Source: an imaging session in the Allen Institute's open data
# A kilometre of running, then rest: one visual cortex in two states

This mouse ran for 32 minutes almost without a break, at a median 55 cm/s, and covered about a kilometre. Then it stopped, and it sat for most of the remaining 40 minutes with its pupil at 58% of its running width. By luck, an identical series of gratings was shown once in each half.

Rest did more than turn vision down. In the running mouse, a flashed grating raised a smooth swell of activity. In the resting mouse, most of the same gratings set two visual areas dipping and rebounding together about five times a second. In the upper layers of primary visual cortex the response even changed sign, so that a grating made the tissue quieter than a grey screen did. Yet most tuned cells kept their preferred orientation. These two states also bear on the question the experiment was built to ask: does visual cortex signal an error when the world fails to move in step with the animal?

## The circuit and the experiment

Primary visual cortex (V1) receives the retina's signals through the thalamus and passes them to the neighbouring lateromedial area (LM), which projects back. Both areas also receive signals about movement and arousal. One theory holds that their upper layers subtract the image motion predicted from running from the motion actually seen, and report the difference.

The mouse was a three-month-old male, head-fixed on a running disc, with no task or reward. Its neurons, excitatory and inhibitory alike, carried a fast calcium indicator concentrated in the cell body. The recording followed 1,508 cells about 11 times a second, at roughly 60, 200, 300 and 400 µm deep in each area. The 200 µm planes should lie in layer 2/3, and the deeper ones around layer 4 and the top of layer 5. The shallowest planes held only about 60 cells each, many of them dim. The two sites viewed neighbouring parts of the screen, about 15° apart. Activity is given as percentage change in fluorescence.

Full-screen gratings were first flashed for 0.37 s every 0.7 s, drifting in 14 directions at 2 cycles per second. Then, for 26 minutes, the disc drove a continuous grating. This coupling was interrupted 140 times for 0.35 s: the grating halted, went blank, or turned by 45° or 90° and drifted at a fixed 2 cycles per second. The flash series was then repeated. Later blocks included a single grating flashed at varied spacings, a replay of recorded grating motion with the same four interruptions, and small patches that mapped receptive fields.

## At rest, most flashes make both areas ring

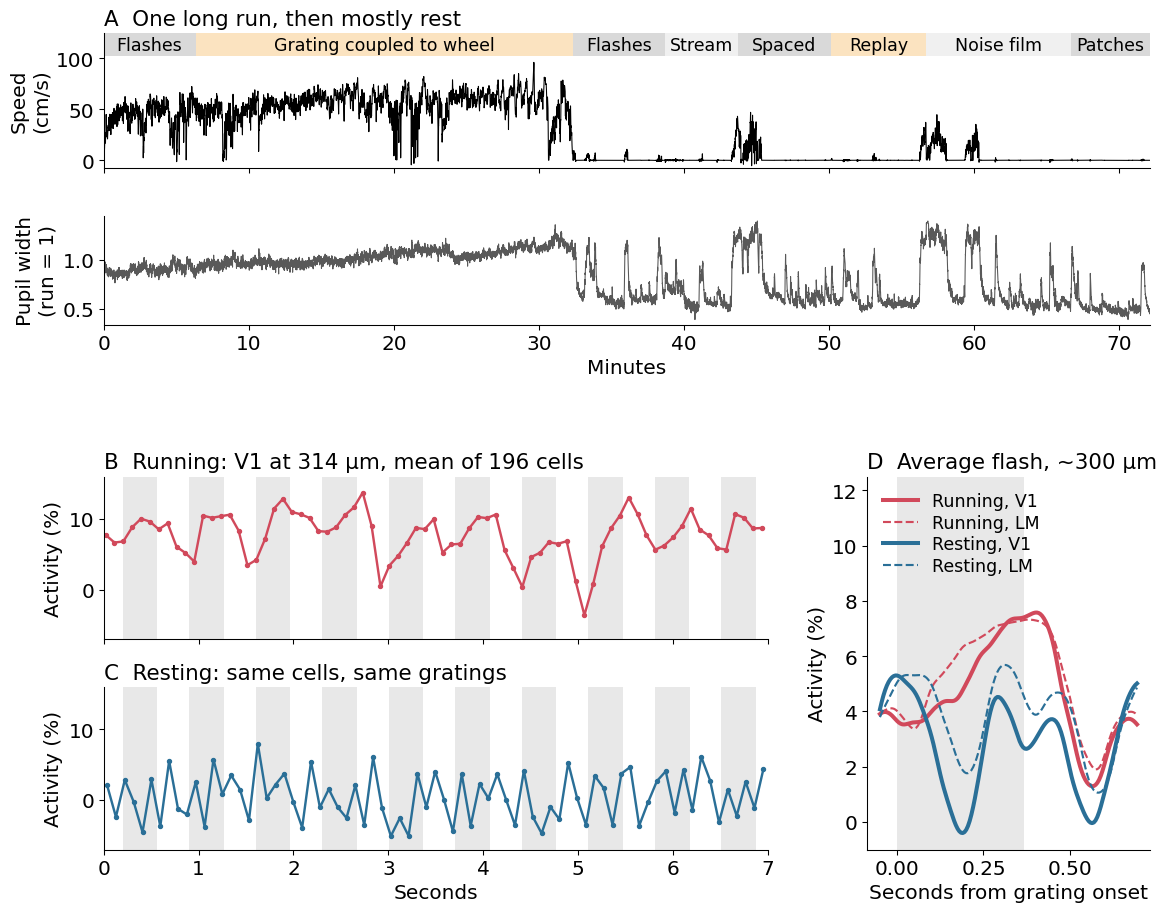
*Running and pupil across the session (A), the same ten trials in each state (B, C; the resting stretch is an especially rhythmic one), and the average over 306 matched trials (D). Grey bars in B to D mark gratings.*

During the run, population activity climbed while each grating was on. At rest it dropped to a trough 0.19 s after onset, rebounded, and dipped more weakly near 0.38 s. A third trough, at 0.57 s, followed the grating's disappearance in both states. The resting troughs fell at nearly the same moments in all six well-populated planes. The first was significant in 75% of all cells, while 2% moved the opposite way. During running those fractions were 16% and 20%. The second was significant in only 18% of cells at rest.

The ringing depended on orientation. Gratings at least 45° away from the orientation of the coupled grating gave a first trough 2.6% deep and a clear second one. Gratings at the coupled orientation gave a first trough a quarter as deep, and no second. The spaced flashes and the replayed grating shared that orientation, and neither rang. A guess is that 26 minutes of exposure had adapted the circuit, though the bias could be built in.

Cells also fluctuated together from trial to trial. With the average flash response set aside, the correlation between two cells' fast fluctuations rose from 0.024 to 0.084 in V1 at 314 µm, and from 0.021 to 0.081 in LM at 300 µm. It rose at least threefold in all six planes. This was reversible, so it cannot be put down to the passing of time alone. On all 12 later occasions when the mouse clearly stirred from rest, the fast fluctuations weakened, typically to 40–50% of their former power.

Brain movement is an unlikely cause. The troughs were locked to the stimulus, came while the disc was still, and were at least twice as deep in bright, active cells as in bright, quiet ones. Half of all cells still showed the first trough after the whole surrounding glow was subtracted.

Other work has found a 3–5 Hz rhythm in mouse V1 that visual stimuli can trigger and that reduces responsiveness (Einstein and colleagues, 2017). It has been tied to the loop between cortex and thalamus (Nestvogel and McCormick, 2022). This may be the same rhythm, with a volley of input followed by shared silence and a rebound. Its frequency is approximate, since it rests on two cycles at the limit of what this imaging can follow.

## In upper V1, the response changes sign

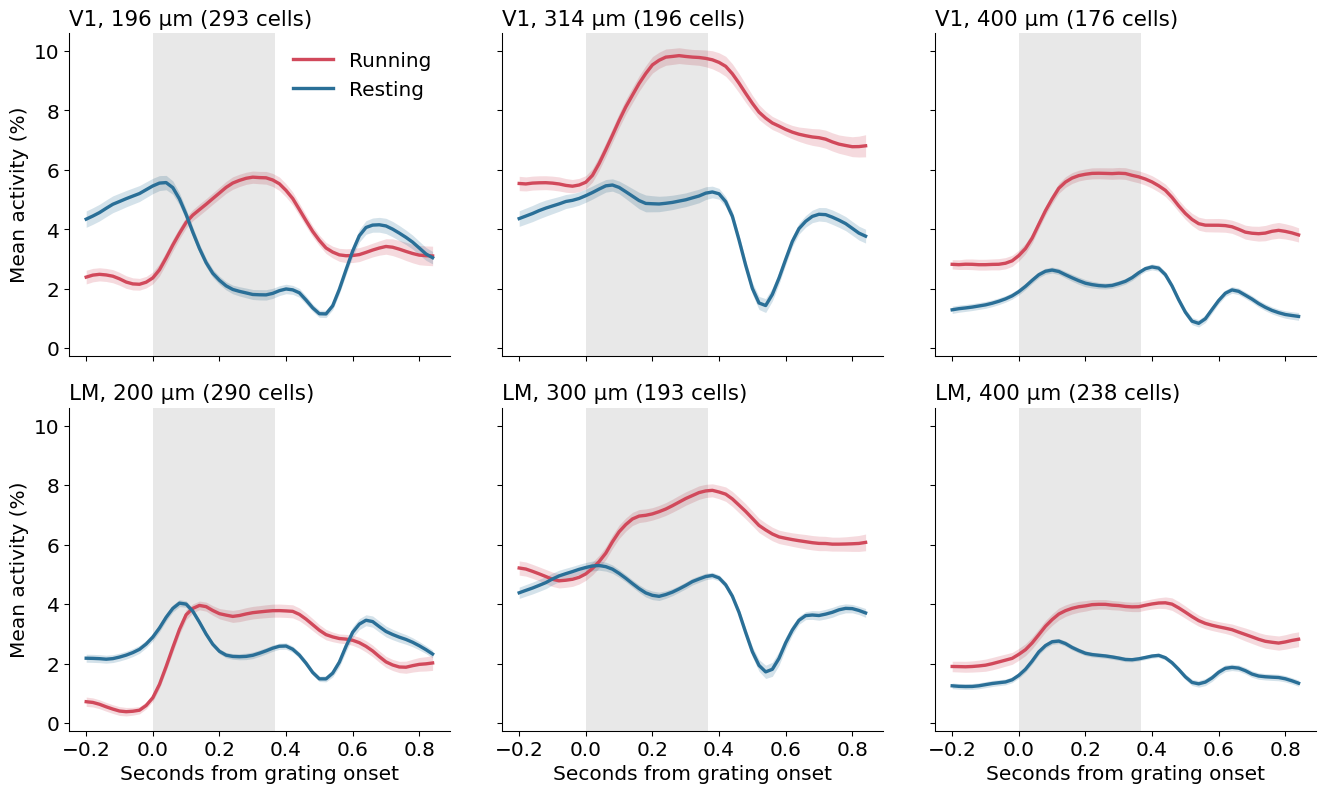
*Population responses to one grating, at the coupled orientation, during a later running bout (46 trials) and at rest (146 trials). Shading around the curves is the standard error.*

A short bout of running during the spaced flashes allowed the two states to be compared only minutes apart. While the mouse ran, the grating raised mean activity by 1.9 to 4.0% in all six planes. At rest, excitation and suppression nearly cancelled in five of them, leaving between −0.2 and +0.9%.

Layer 2/3 of V1 went further. Its response was +3.0% during running and −2.8% at rest. It rose on 45 of 46 running trials and fell on 83% of resting trials. During running, 38% of its 293 cells were excited and 8% suppressed. At rest, 7% were excited and 67% suppressed, or 46% when the number of trials is matched.

Nearly half of the reversal came from the background. On a grey screen this layer was more active at rest than during running, 4.9% against 2.4%. V1 at 400 µm did the opposite, 1.6% against 2.9%. In the running mouse, the upper layer was thus quieter between stimuli and more responsive to them.

The reversal held between the last 20 running trials and the first 20 resting ones, all within 90 seconds, and it survived full subtraction of the surrounding glow. It also appeared in the two long flash series, where other orientations carried it deeper: at rest, the average grating left both 300 µm planes 2–3% quieter than a grey screen did. Arousal without running went part of the way. On 17 trials with a dilated pupil but an almost motionless disc, the layer 2/3 response was −0.5 ± 0.5%, neither suppression nor excitation.

Many suppressed cells could still see. At rest, 81% of them, against half by chance, increased their activity for a 20° patch at their best location, judged on separate trials. This points to surround suppression, in which a large stimulus recruits more inhibition than excitation, although the patches were also finer and faster than the large grating. Locomotion is known to weaken surround suppression in V1 (Ayaz and colleagues, 2013). Somatostatin interneurons are a candidate source of the inhibition, but that is a guess, because this recording cannot tell cell types apart.

## Orientation preference survives the change

On matched trials of the two flash series, 68% of cells distinguished among the grating directions during running and 56% at rest. Of the 713 cells tuned in both states, 78% kept their preferred orientation to within 22.5°.

Running did not apply one common gain. The tuned part of the response was 1.5 times larger in the median tuned cell, but it more than doubled in 35% and fell below half in 10%. The median gain was 1.9 in V1 layer 2/3, 1.3 in LM layer 2/3 and 1.1 in deep LM. Half an hour separated the series, so adaptation, slow drift and a shift in gaze may contribute to these figures.

The whole population identified which of 14 directions had appeared on 97% of held-out running trials and 92% of resting trials. A readout trained on running still scored 84% at rest. V1 layer 2/3 fell from 94% to 76%, while LM layer 2/3 went only from 97% to 95%. LM mostly had more accuracy to spare: smaller groups of its cells that matched V1 during running fell to about 80% at rest, and LM at 300 µm fell from 90% to 71%.

Distance mattered little. During running, cells 15–50 µm apart shared trial-to-trial variation with a correlation of 0.058. The figure was 0.043 beyond 200 µm, about 0.04 between depths and 0.031 between areas. Neighbours' tuning curves were barely more alike than those of distant cells, 0.036 against 0.018. This fits a circuit in which wiring among intermingled cells sets preference, while widely shared inputs set the state.

## Interruptions recruit different cells, with or without running

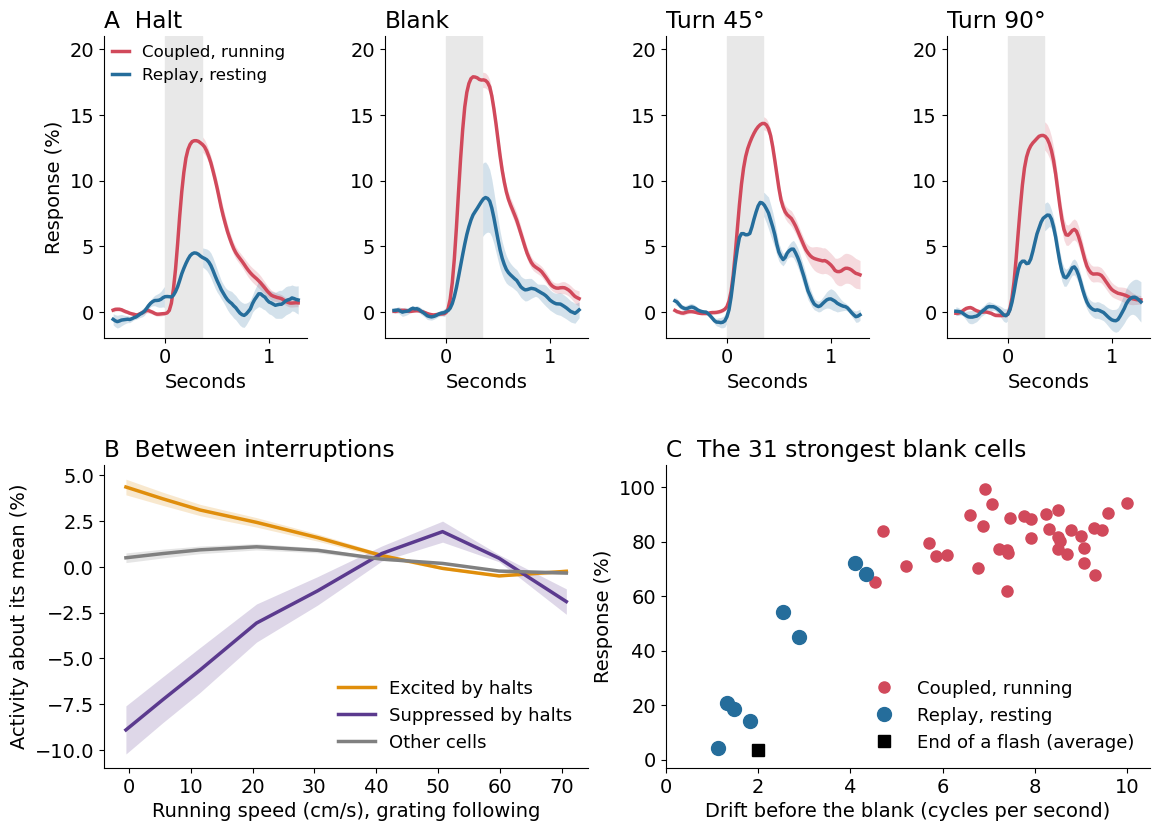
*Responses of excited cells, chosen on separate trials (A). Activity of halt-sensitive cells as the mouse varied its own speed (B). Responses of the strongest blank cells against the speed of the grating that vanished; each circle is one blank (C).*

Because the mouse ran so fast, the coupled grating swept past at about 8 cycles per second. Interrupting it produced responses that reached half height in 0.10–0.13 s. Halts excited 29% of cells and suppressed 10%. Blanks excited 25%, and the two turns 27% and 31%. With the surrounding glow fully subtracted, each event still excited 22–26%.

The population reported what had happened. Its pattern identified the kind of event on every one of 124 held-out interruptions, those that came during running and well apart from others. In all, 57% of cells were excited by at least one kind and only 6% by all four, though that is ten times the overlap expected by chance. A cell's response to a turn followed its ordinary preference for the new orientation, with correlations of 0.48 and 0.55 across cells.

Earlier recordings found halt responses mainly in the upper layers of V1 (Jordan and Keller, 2020). Here, halts excited 31–36% of V1 cells at every depth. In LM the fraction grew with depth, from 18% at 200 µm to 34% at 400 µm. The deepest layers were out of reach.

The same cells responded during replay, when the mouse sat still and the grating owed nothing to its legs. The readout trained on coupled running named 26 of 30 replayed events correctly. Replay responses were smaller: 31% of the coupled size for halts, 42% for blanks and about half for turns, each from only seven or eight events. Much of the pattern is therefore visual. The shortfall cannot be read as a prediction error, because replay also drifted three times more slowly and reached a cortex in its resting state.

## Halt cells prefer a slow world

The mouse supplied a cleaner test by occasionally slowing down. The grating then slowed too, exactly as its movements predicted, so a pure error detector should have stayed quiet.

Instead, 73% of the 435 halt-excited cells were more active below 15 cm/s than above 45 cm/s, against 48% of cells indifferent to halts. Of the 150 halt-suppressed cells, 83% were less active. Across all cells, the effect of voluntary slowing correlated with the halt response at 0.48, and nearly as well, about 0.4, with responses to turns, which also slowed the drift. The slow moments totalled only 26 seconds, but the rise in halt-excited cells exceeded all 1,000 comparisons with the timing shifted.

The image seems to matter more than the legs. Slowing raised halt-excited cells by 3–4% when the grating slowed with the mouse, and by only 0.7% during the uncoupled flashes. During replay, with the mouse still, their activity fell modestly as drift quickened (correlation −0.19), while that of halt-suppressed cells rose (+0.38).

A halt thus appears to hand activity from cells that prefer fast motion to cells that prefer slow motion. Muzzu and Saleem (2021) proposed this account, while Vasilevskaya and colleagues (2023) argue that visual responses amplified by running cannot explain the whole signal. This session leaves room for their objection. Voluntary slowing produced only about 40% of the 8.2% time-averaged response to a halt, and responses to flashed stationary gratings predicted halt responses only weakly (0.31). Halt responses also grew with running speed (rank correlation 0.52). An error signal would do that, but so would a visual response to a more abrupt stop.

## A few cells signal the end of fast motion

Most responses to interruptions were modest, around 5%, but each kind of event drove roughly 30 to 40 cells above 30%. Blanks drew the most extreme responses, the largest exceeding 400%. Of their 31 strong responders, the typical one answered 97% of blanks. Sixteen lay in the two deep LM planes, which held 29% of all cells, a concentration that needs confirming in other mice.

Grey alone did not drive them. In the first 0.4 s after the coupled grating vanished, they rose by about 80%. When a flashed grating of the same orientation gave way to grey, also during running, they rose by 4%. Halts and 90° turns gave about a third of the blank response.

Nor did they need motor coupling. Their response followed how fast the grating had just been moving (rank correlation 0.86 over eight replayed blanks). In the resting mouse, the four blanks that ended drift slower than 2 cycles per second raised them by 14%. The two that ended drift faster than 4 cycles per second raised them by 70%, about as much as coupled blanks at similar speeds. For these cells, drift speed could explain nearly the whole gap between replay and running. Flashes were brief as well as slow, so duration may also contribute. One plausible mechanism is a rebound from inhibition driven by fast motion.

## Cortex first, then the eye, then the legs

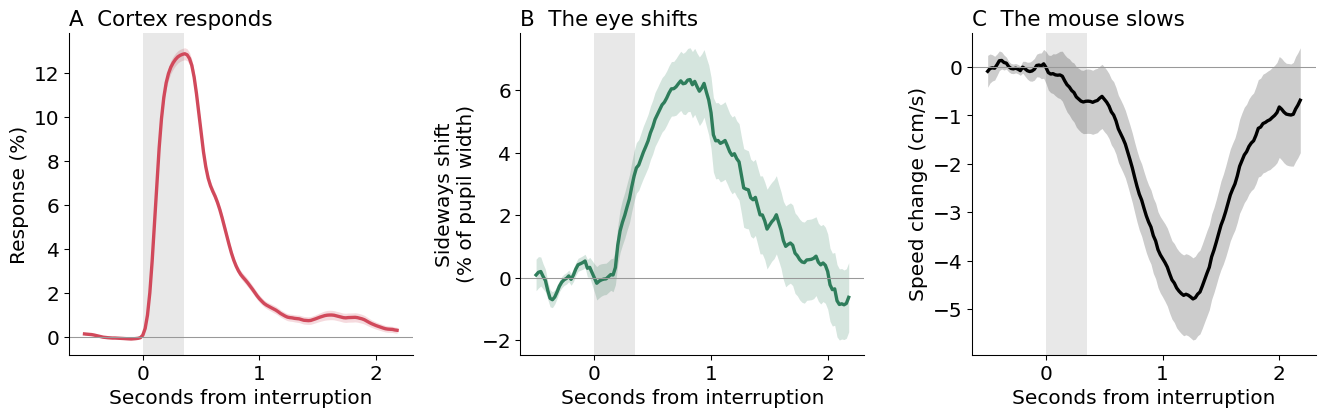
*Averages over 124 interruptions during running. The first panel shows the cells excited by each event.*

The interruptions changed the animal's behaviour. About 0.2 s after onset, the eye began to shift sideways, by an average of about 6% of the pupil's width. It crept that way most of the time anyway, but shifts beyond about a tenth of the pupil's width followed 37% of interruptions and only 6% of random moments. Running then slowed by 4.4 cm/s, about 8%, reaching its low point at 1.3 s. All four kinds of event had similar effects, and the pupil did not measurably dilate.

These movements came too late to start the cortical response, though they may add to its later part. Halts followed by large eye shifts gave responses of 9.2%, and the remaining halts still gave 7.2%. In the resting mouse, replayed interruptions barely moved the eye.

Between the first and last nine minutes or so of coupling, the eye shift shrank by nearly two thirds, while the slowing stayed at 5 cm/s. The cortical response to 90° turns lost a quarter of its size over the block, whereas the halt response hardly changed. A guess is that the eye shift is an orienting reaction that habituates, while the slowing is a more automatic reaction to disturbed visual flow. Nothing here shows that the recorded cells cause either.

## What this mouse adds

In this one animal, orientation preference was fairly stable, while the size, timing and even sign of the population response depended on behavioural state. The state was not under experimental control, and running, arousal and fatigue changed together. Even so, the resting cortex was clearly more than a weaker copy of the running one, which makes it a poor baseline for measuring prediction errors. Responses to broken visual feedback were strong and specific, and they drew substantially on cells' preferences for orientation and speed and on how fast the image had just been moving. Whether a motor prediction adds to them remains open.

